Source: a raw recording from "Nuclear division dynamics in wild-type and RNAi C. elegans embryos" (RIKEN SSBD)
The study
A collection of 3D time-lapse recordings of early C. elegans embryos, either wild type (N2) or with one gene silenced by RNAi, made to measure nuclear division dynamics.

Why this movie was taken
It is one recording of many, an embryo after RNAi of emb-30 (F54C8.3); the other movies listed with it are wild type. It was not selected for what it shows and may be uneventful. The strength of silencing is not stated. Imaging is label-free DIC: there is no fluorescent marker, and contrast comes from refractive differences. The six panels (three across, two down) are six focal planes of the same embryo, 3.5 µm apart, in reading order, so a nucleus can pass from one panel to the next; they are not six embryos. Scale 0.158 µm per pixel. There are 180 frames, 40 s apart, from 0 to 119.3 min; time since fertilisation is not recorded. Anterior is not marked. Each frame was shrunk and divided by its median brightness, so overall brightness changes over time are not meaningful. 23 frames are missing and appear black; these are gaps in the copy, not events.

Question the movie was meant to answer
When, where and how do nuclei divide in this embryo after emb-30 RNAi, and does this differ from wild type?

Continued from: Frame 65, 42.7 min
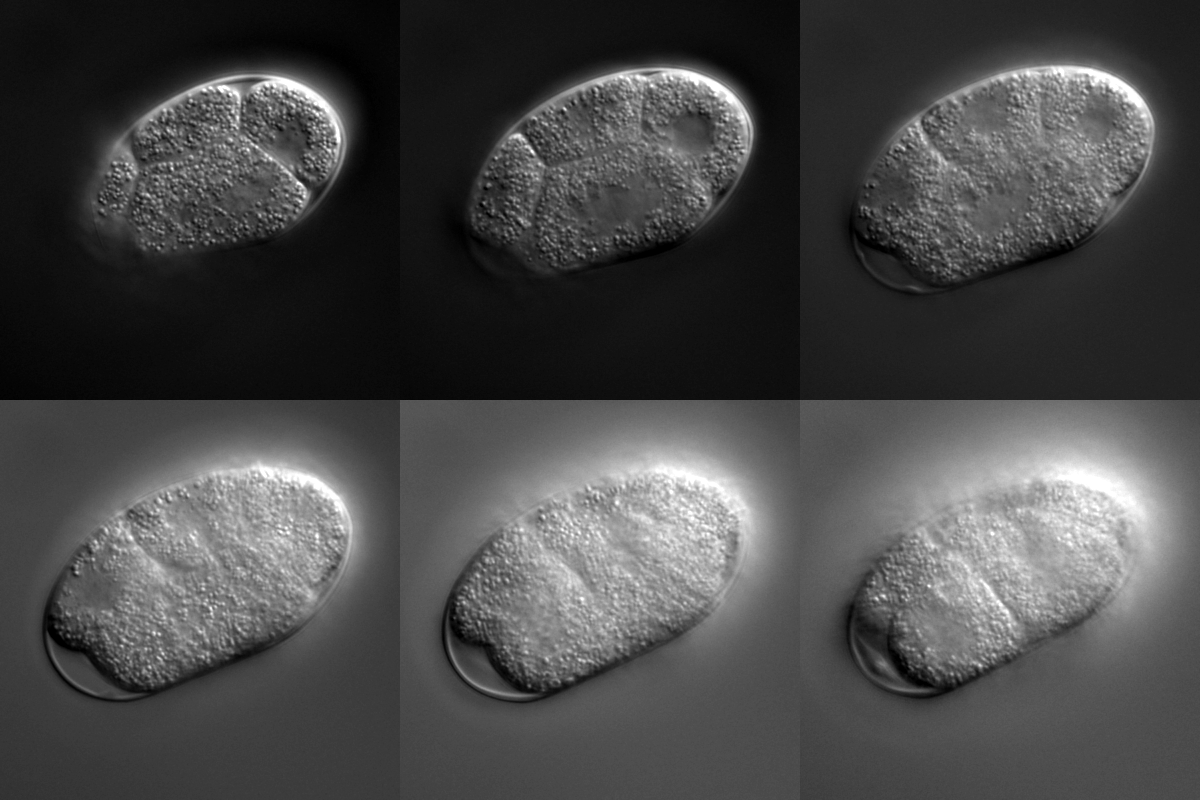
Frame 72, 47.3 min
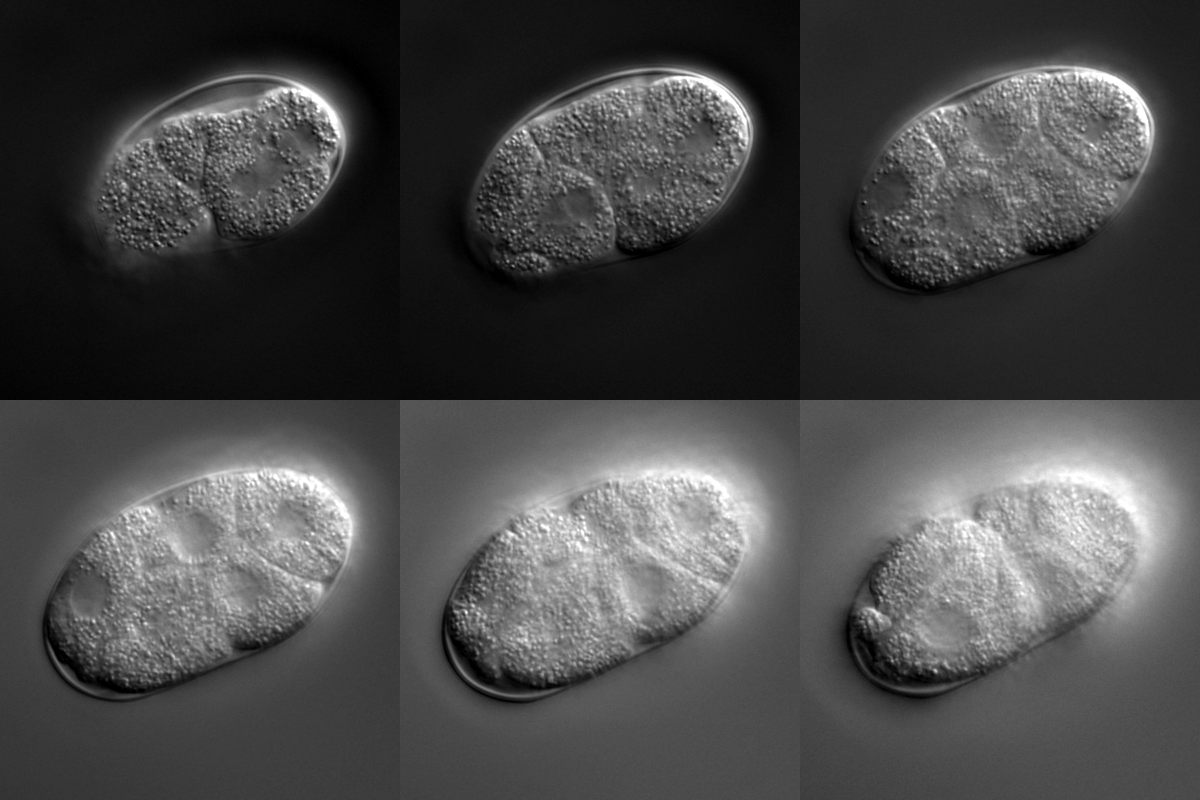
The embryo is leaving its third round of mitosis. ABp's daughters are the first to rebuild crisp nuclei, one in the middle planes by 45.3 min and the other deep and more posterior by 46.0, so its spindle did run through depth and its exit was as prompt as ABa's.

EMS now divides along the embryo's long axis. Its spindle zone is still undivided at 44.0, but by 45.3 a cleft cuts the shallow planes into anterior and posterior daughters, presumably MS and E, whose nuclei sharpen between about 46.7 and 48.0. Envelope loss to cleft took roughly 6 min in EMS, against 3–5 in ABa; a missing frame just before the cleft makes the excess uncertain, and it is not the prolonged metaphase expected of strong APC loss.

ABa's daughters also re-form nuclei, one at the anterior end by about 45.3 and the other in the deepest plane by 47.3. As these cells relax and spread, the gap beneath the anterior eggshell largely closes.

At least six nuclei are now distinct. P2 still has a posterior clearing, but it spans several planes, so I cannot tell an interphase nucleus from a tilted spindle. Its later timing still fits normal lineage asynchrony.

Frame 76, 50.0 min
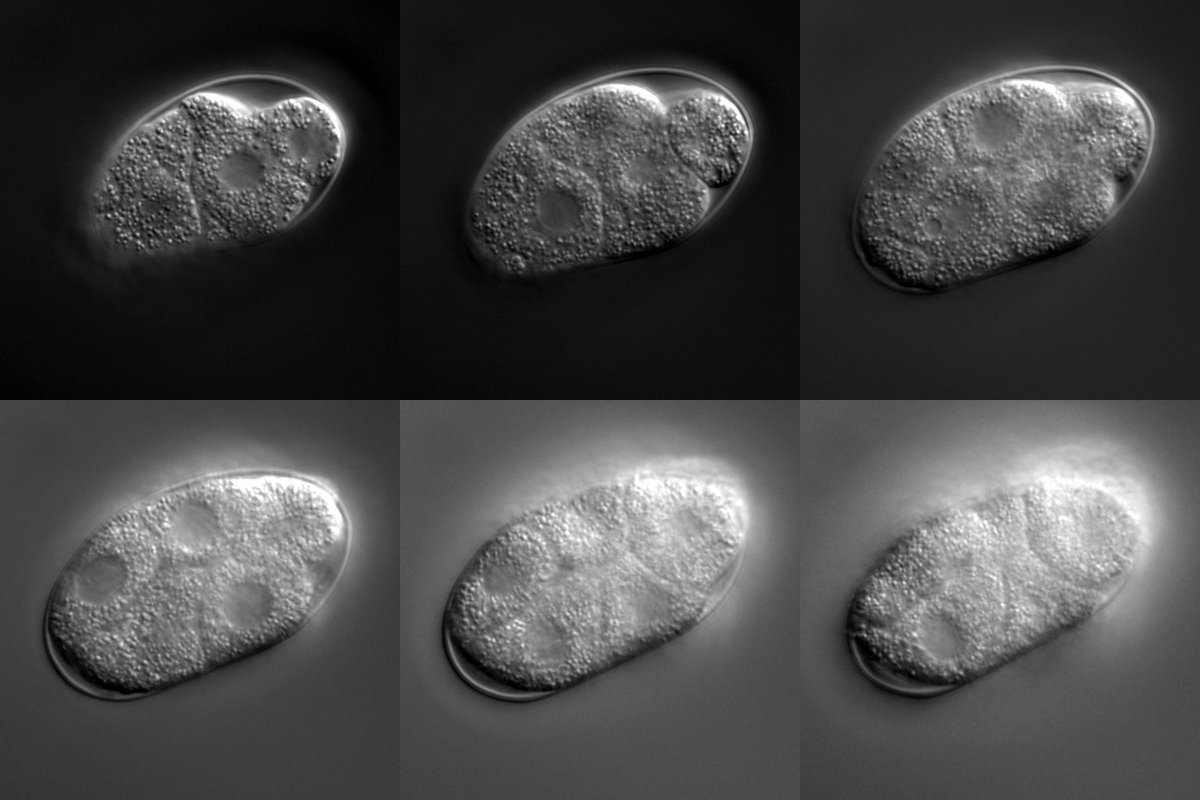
P2 is now dividing, last in the four-cell round, bringing the embryo to probably eight cells. A notch enters the posterior cortex in the shallow planes at 48.0 min, clefts flank a rounded bud by 48.7, and by 49.3–50.0 a small cell stands out above a larger, rounded deep cell. P2's spindle was therefore probably tilted through depth, which explains the clearing I could not classify at 47.3. The unequal sizes suggest P3 shallow and C deep, as expected of an asymmetric germline division. P2's nucleus was still distinct at 42.7, so it took no more than about 5 min from an intact nucleus to the first furrow, again giving no sign of sustained metaphase arrest.

The six other nuclei grow and sharpen, so the AB and EMS daughters are settling into interphase. From 48.0 a tiny smooth ring persists beside the nucleus of the anterior EMS daughter, presumably MS. A similar small inclusion lay in EMS before it divided, at 36–37 min. If they are the same body it cannot be a micronucleus made by EMS's mitosis; a vacuole or an internalised polar body is more likely.

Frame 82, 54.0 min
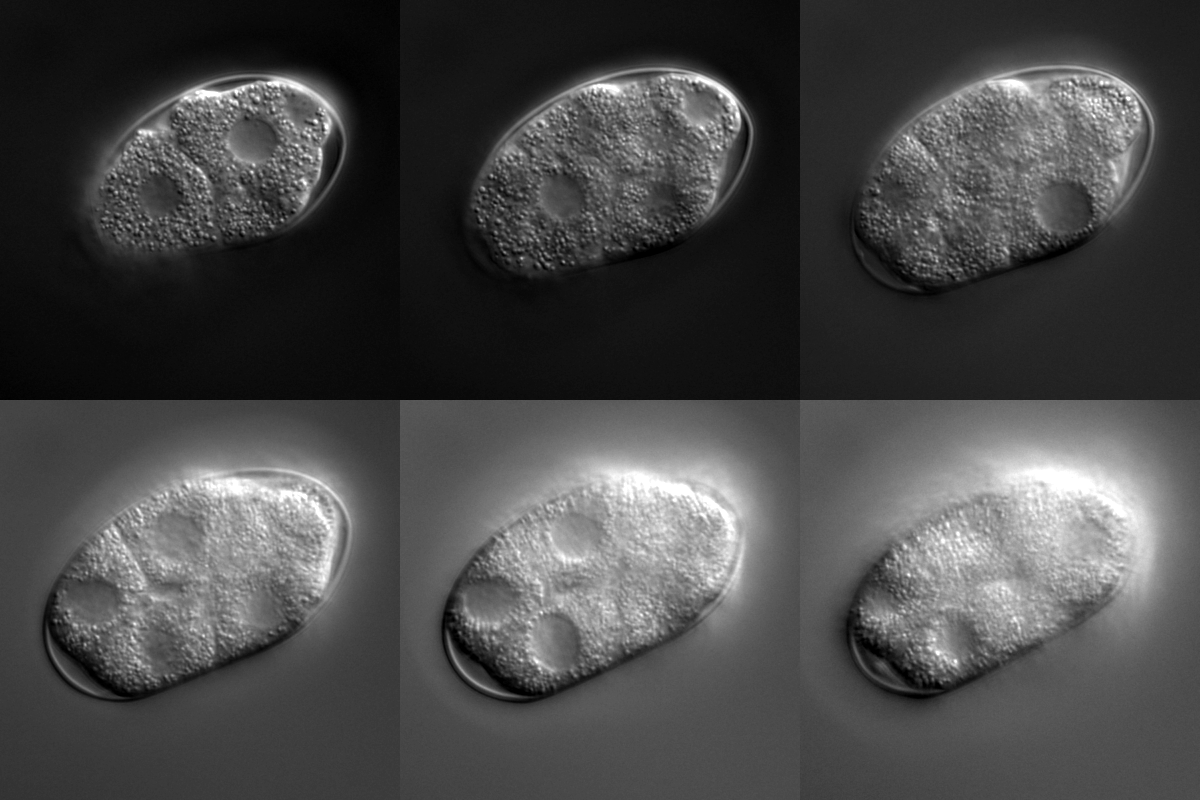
P2's daughters have completed mitotic exit, and all eight cells now appear to be in interphase. Presumed P3 forms a small, crisp nucleus by about 51.3–52.0 min, some 3–4 min after P2's first notch, while its deeper sister, presumably C, shows a smooth nucleus from 50.0 to 51.3. Such prompt envelope reassembly again argues that cyclin B is being cleared. The older nuclei look large and smooth, with no breakdown yet.

From about 52.0 the cells also shift together, most strongly between 52.7 and 54.0. Nuclei along one flank sink (the central one from the third plane to the fourth and fifth), while those on the opposite flank rise, including a posterior one from the fourth to the third. Focus drift would move both flanks the same way, so this is probably a roll about the long axis, of the cells within the shell or of the whole egg. P3's rounded bud loses prominence, through flattening, tilting or both. The tiny ring is no longer evident at 54.0, perhaps simply carried out of view.

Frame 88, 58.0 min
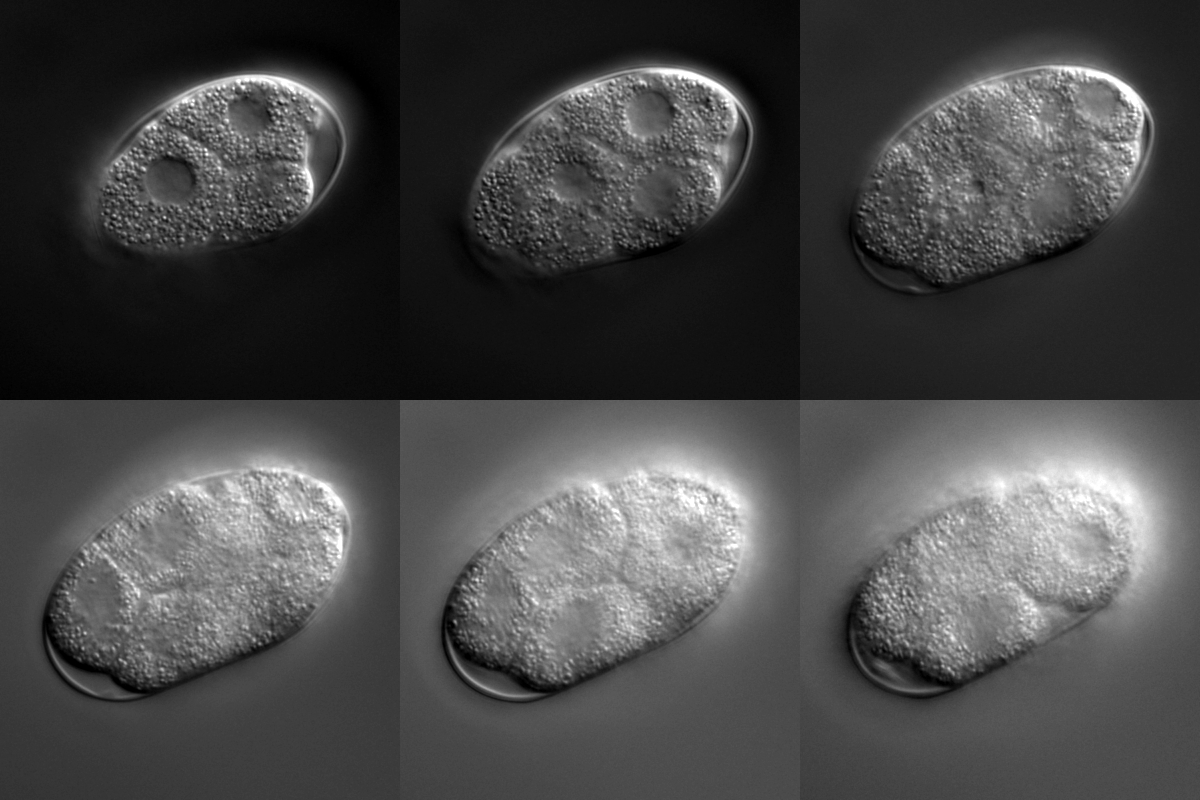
Four of the eight cells are entering mitosis nearly together, and they are probably the AB granddaughters (ABal, ABar, ABpl, ABpr). Their nuclei stay mostly crisp until about 56.0 min, then blur between 56.7 and 58.0 into broad granule-poor clearings, consistent with envelope breakdown and spindle assembly. These are the anterior-end cell, the two neighbouring middle-to-deep cells and the posterior flank cell.

The two large shallow nuclei, in the EMS daughters MS and E, and presumed P3's small one stay sharp, and presumed C's remains recognizable in the deepest planes. The synchronous AB group ahead of slower P1 descendants matches wild-type order, and the shallow pair's slower cycle independently supports its EMS origin.

No new furrow is evident, so metaphase timing cannot yet be judged. The roll continues: the posterior flank nucleus rises while P3's sinks to the third plane. Clefts sharpen, notably around C, probably from this turning plus mitotic rounding of its neighbours.

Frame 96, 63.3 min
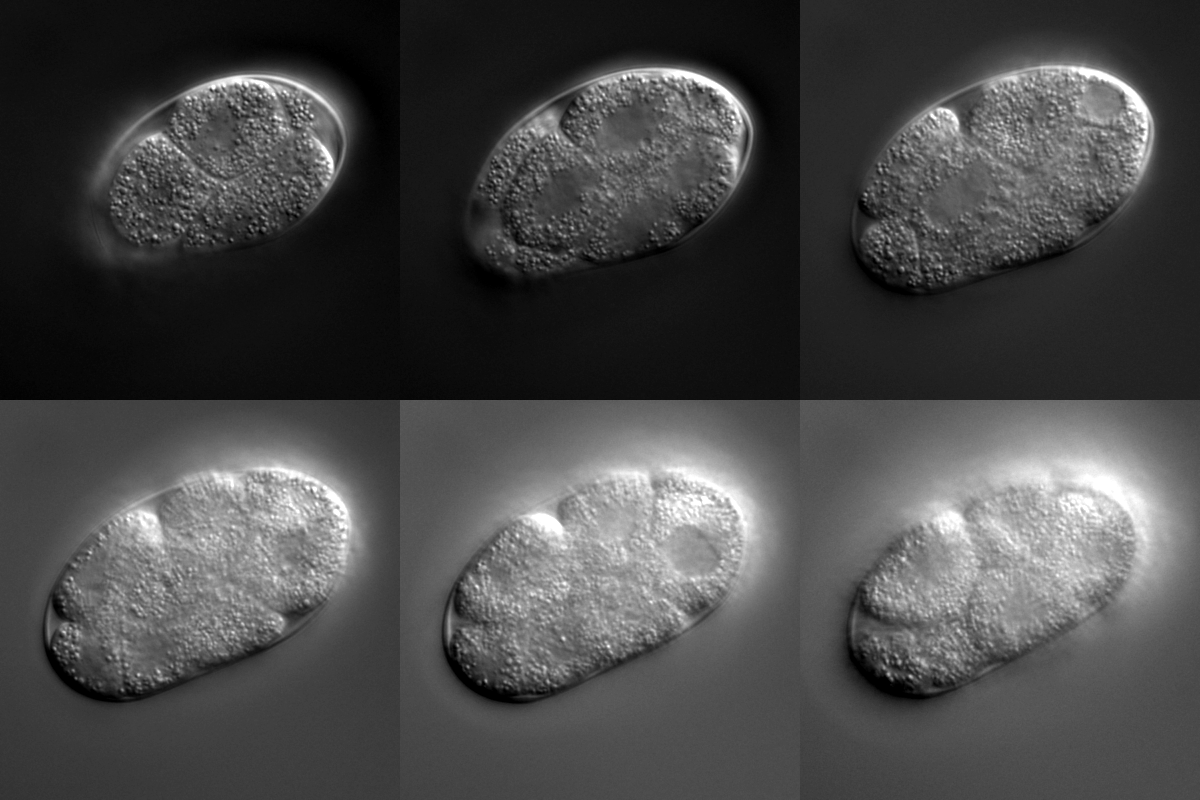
The AB granddaughters are now leaving mitosis, apparently as a group, while the presumed MS and E cells enter it. At 61.3 min the AB cells still show mainly broad clearings, with only a small notch on the anterior flank from about 60.6. By 63.3 deep clefts cut that flank, a small rounded cell stands out at the anterior end, and the deepest plane shows a rounded cell with a smooth area, probably a re-forming nucleus. The new daughters also fill the anterior gap. Envelope loss to cleavage took about 4–6 min, so the cells show no sustained metaphase hold. I cannot trace all four furrows, so twelve cells is an expectation, not a count.

The two shallow nuclei stay crisp through 61.3, then blur into diffuse clearings, consistent with envelope breakdown. Their near-synchrony behind AB supports the MS/E identities. Presumed C and P3 remain in interphase, preserving normal lineage order.

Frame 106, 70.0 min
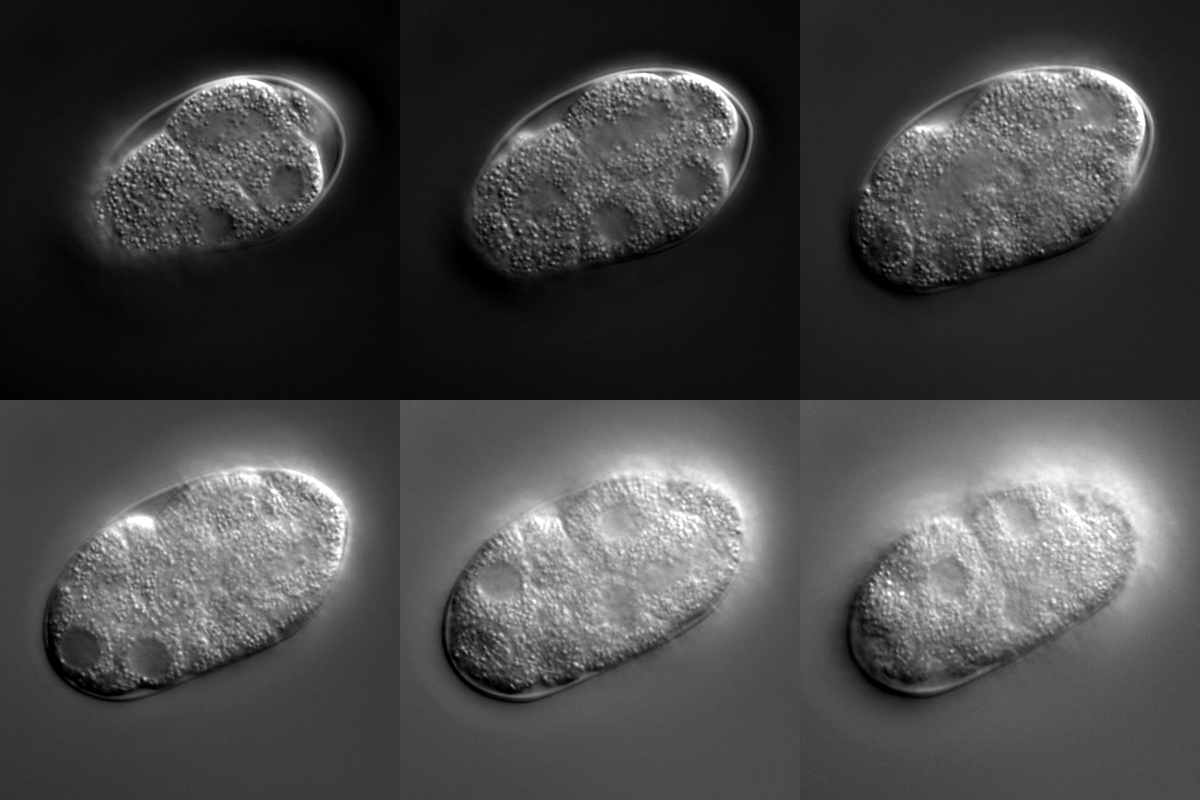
The AB lineage has finished its third round, and all its daughters appear to be in interphase. By 64.6 min, fresh clefts on the flank opposite the anterior notch set off two rounded cells in the shallow planes. Nuclei sharpen at about 66.6–68.0. I can now place about eight, although two deep ones are faint: two at the anterior end, two on the anterior flank, two deep and central, and two in the shallow planes toward the posterior. With MS, E, C and P3, that supports twelve cells. Synchronous re-formation suggests that residual APC activity was enough in every AB cell.

MS and E are different. Their broad granule-poor clearings persist at 70.0, with E's elongated along its cell, probably a spindle, yet neither shows a clear furrow about 7 min after losing its nuclear outline, longer than the 4–6 min their AB cousins needed in this same embryo. Slow anaphase onset from low APC activity would do this; a furrow tilted through depth could be missed, but both cells remain single in every plane I can follow. C's crisp nucleus becomes a diffuse clearing from about 66.6, so it is probably in mitosis too. P3 shows no division.

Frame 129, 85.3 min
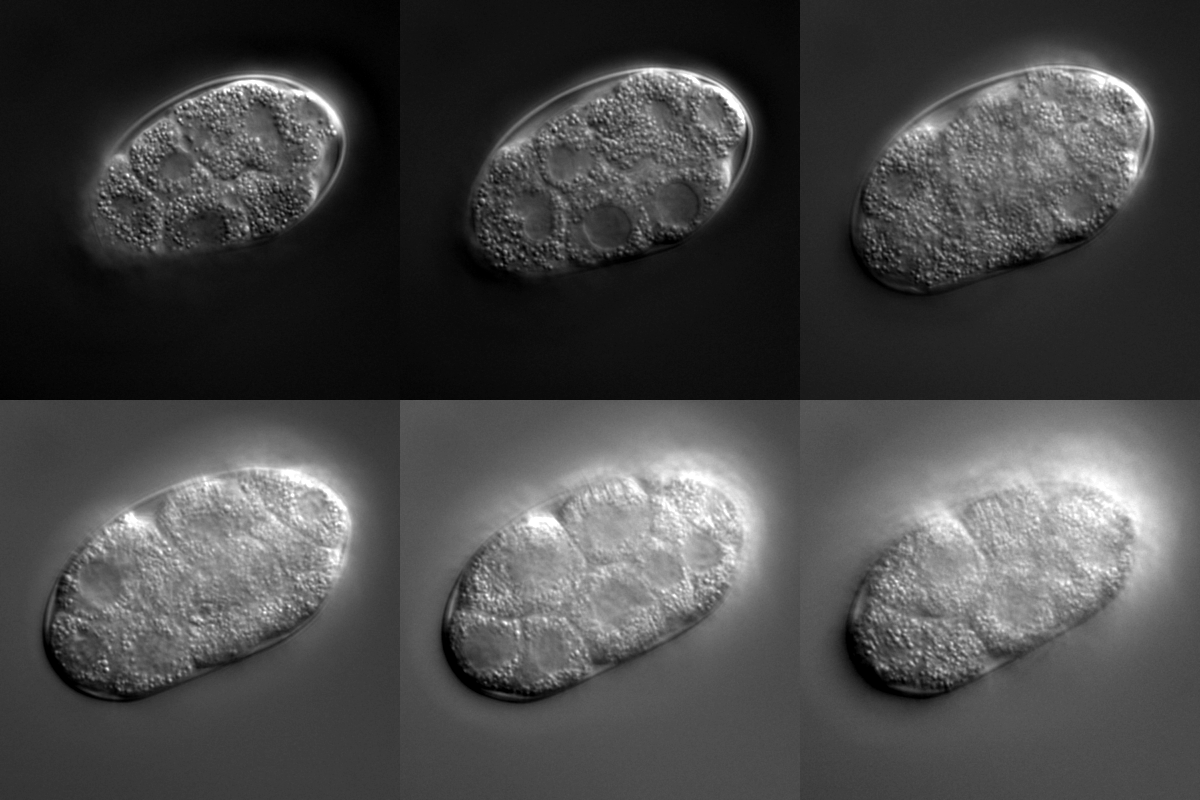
MS and E are held in mitosis far longer than their neighbours. MS cleaves only now: its furrow begins at about 74.6–75.3 min, a boundary separates two cells by 77.3, and both daughters have small nuclei by about 79–82. That is roughly 12 min from nuclear loss to furrow, against 4–6 min in AB. E does worse. Its elongated, spindle-like clearing is still undivided and without a crisp nuclear outline at 85.3, some 22 min after its nucleus was lost. Late APC activation, through weak residual activity or a spindle checkpoint that stays on, would explain both, though no marker here reports either.

Other P1 descendants are less affected. A rounded boundary divides deep posterior C by 72.0–72.6, about 6 min after its nucleus blurred, and its daughters rebuild two deep nuclei. P3's nucleus fades at about 73–74; a small cell rounds up at the posterior tip by 77.3, shows a nucleus by about 80 and flattens by 85.3, so it is probably a P3 daughter.

By 85.3 the anterior and deep AB nuclei have become larger and hazier, with sharper cell clefts, probably entering the next mitosis. The two shallow AB nuclei remain crisp, so AB synchrony may be loosening.

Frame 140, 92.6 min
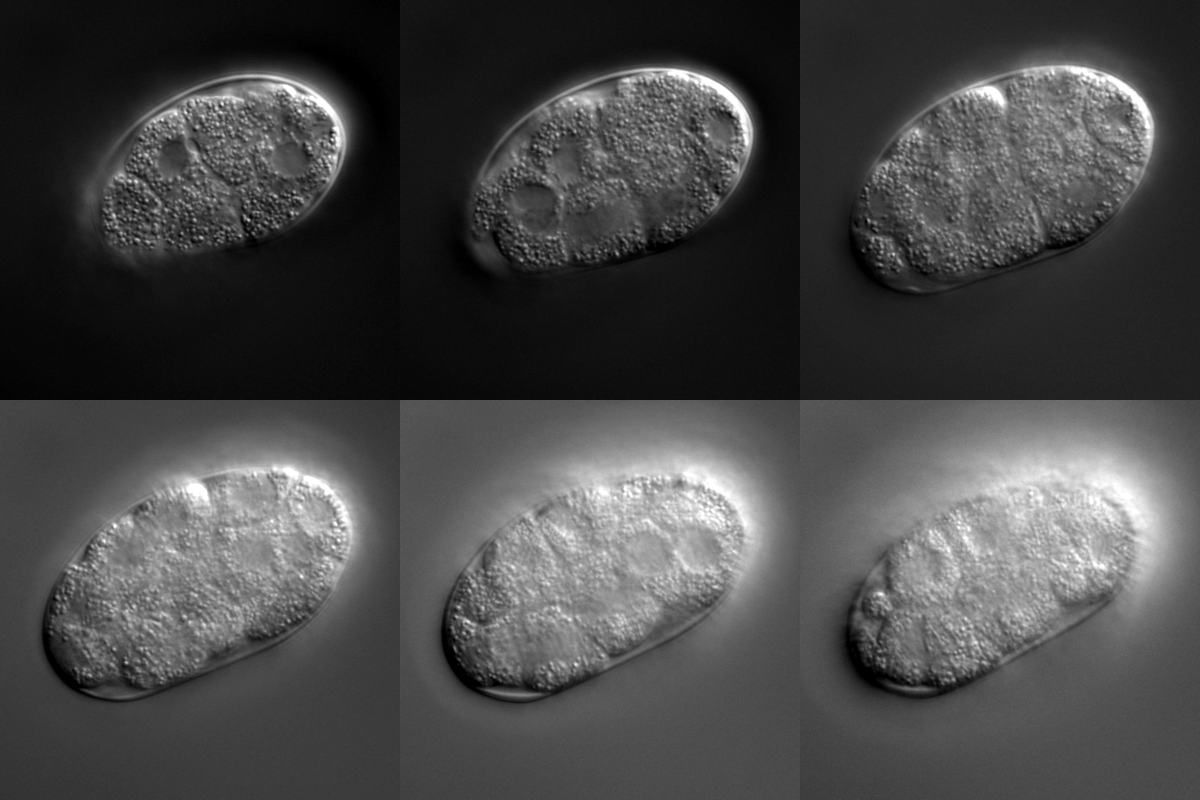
The AB lineage is now in its fourth round of mitosis, while E finally rebuilds nuclei without having divided. E's long clearing shortens between about 86 and 88 min, becomes a two-lobed smooth area by 90.6–91.3, and by 92.6 one lobe has a crisp outline. No furrow passes between the lobes. E has thus spent about 27 min between losing and regaining a nuclear outline and seems to leave mitosis with its nuclear material in two adjoining masses in one cell. The MS daughters' nuclei stay sharp, so this failure is not shared by its neighbours.

Among AB cells the deep ones go first: nuclei already hazy at 85.3 blur into broad clearings by 88.0. By 91.3 a rounded cell with a smooth, probably re-forming nucleus stands out on the anterior flank, and by 92.6 new clefts and small rounded cells mark that flank and the anterior tip. The shallow AB pair loses crisp outlines between 86.6 and 89.3 and has no clear furrow yet. Deep-cell timing of about 6 min argues against a sustained hold in AB.

AB's cycle has lengthened to roughly 27–31 min from about 17–21, mostly in interphase. Wild-type AB cycles also lengthen, so this alone cannot be assigned to emb-30. The paired deep posterior nuclei are probably C's daughters.

